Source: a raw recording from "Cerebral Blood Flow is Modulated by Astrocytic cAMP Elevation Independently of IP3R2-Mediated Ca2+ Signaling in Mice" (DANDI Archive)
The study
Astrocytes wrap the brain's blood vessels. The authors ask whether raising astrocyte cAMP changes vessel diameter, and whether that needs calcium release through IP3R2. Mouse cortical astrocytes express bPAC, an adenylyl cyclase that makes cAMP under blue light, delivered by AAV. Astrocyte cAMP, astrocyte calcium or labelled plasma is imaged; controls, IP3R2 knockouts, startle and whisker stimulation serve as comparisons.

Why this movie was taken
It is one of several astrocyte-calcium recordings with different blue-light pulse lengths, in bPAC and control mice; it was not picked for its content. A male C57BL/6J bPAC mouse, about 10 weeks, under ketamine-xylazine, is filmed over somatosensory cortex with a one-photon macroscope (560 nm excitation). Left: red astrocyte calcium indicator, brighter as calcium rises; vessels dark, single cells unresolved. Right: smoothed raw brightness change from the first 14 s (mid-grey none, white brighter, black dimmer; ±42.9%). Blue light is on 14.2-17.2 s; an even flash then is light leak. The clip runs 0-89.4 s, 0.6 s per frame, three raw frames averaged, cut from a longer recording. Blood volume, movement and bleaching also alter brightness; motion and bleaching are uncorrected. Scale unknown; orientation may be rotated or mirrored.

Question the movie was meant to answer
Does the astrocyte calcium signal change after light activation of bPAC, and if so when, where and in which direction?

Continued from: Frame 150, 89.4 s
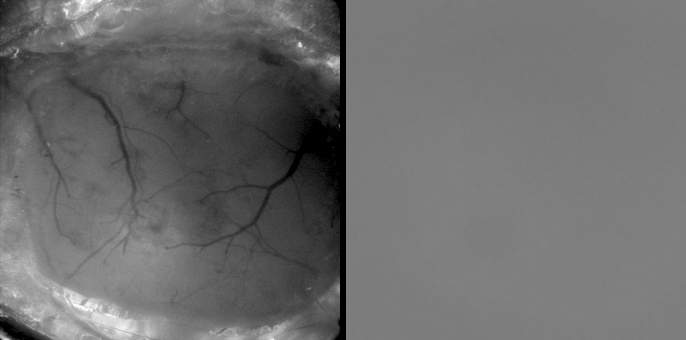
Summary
Astrocytes tile the cortex and wrap its vessels. Blue light makes their bPAC convert ATP to cAMP, which might raise calcium through IP3R2 or another route; the indicator reports only calcium, pooled over many cells. The astrocytes were quiet until 13.8 s, with regional averages within about 0.4% of baseline. At 14.4 s light leak added some 15% everywhere, rim included. From 15.0 s the cortex outpaced the rim, and at 15.6 s a large region passed the map's +42.9% ceiling. The signal reached 50-60% at 16.8 s with leak included and 36-47% at 17.4 s without it, so the astrocyte part levelled off around light-off and only then fell. It was roughly 27-34% above baseline at 19.2 s and 17-22% at 21.6 s, then eased through a slow tail, 7-10% at 43.2 s, to about baseline by 87.6-89.4 s. Pumps clearing calcium would explain the fall; bleaching or other drift makes up much of the late part. No travelling wave or convincing undershoot appeared, and measured surface vessels kept their width within about 1%.

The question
Yes: the astrocyte signal rises after the light. It outgrows the rim from 15.0 s, steepens at 15.6 s, levels off around 16.8-17.4 s and outlasts the pulse by tens of seconds. It involves nearly the whole exposed cortex at once, more strongly on the side of the converging branches. Most of it is probably calcium, and bPAC is probably needed. Two control mice given 0.2 and 1 s pulses show only the leak flash and no lasting rise, two other bPAC mice respond to 3 s much like this one, and in this same mouse a 1 s pulse left the signal climbing for about 2 s after the light. Direct brightening of the indicator by blue light would not do that. No control with a 3 s pulse was compared, and the movie does not report cAMP. Because controls drift nearly 6% below their start by 89 s, a small residual rise at the end cannot be excluded.

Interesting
First, the rise steepened about 1.4 s after light onset, in all regions together. This could be calcium release amplifying itself once cAMP is up. bPAC is fast enough: in neurons, its cAMP-gated current peaks about 1.2 s after a flash, whereas PKA activity driven by a related cyclase peaks after about 2 min [PMC8522238], so an Epac route seems a better guess than PKA. My confidence is low. Faster imaging in IP3R2-knockout mice, with Epac or PKA blocked, would test it.

Second, a 1 s pulse in the same mouse gave a larger peak, near 58%, than this 3 s pulse, 36-47% without leak. The response may saturate with little cAMP, or be limited by stores or desensitisation, but a different session, baseline or order could explain it. Repeating both pulses in random order would tell.

Third, recovery had a fast part, halving in about 4 s, and a slower tail with a halving time of 20-25 s. Pumps may remove most calcium while lingering cAMP sustains a small entry. The two phases are clear, but drift shapes the late tail. Inhibiting phosphodiesterases and imaging cAMP separately, with a 3 s control to subtract, would test the cause.

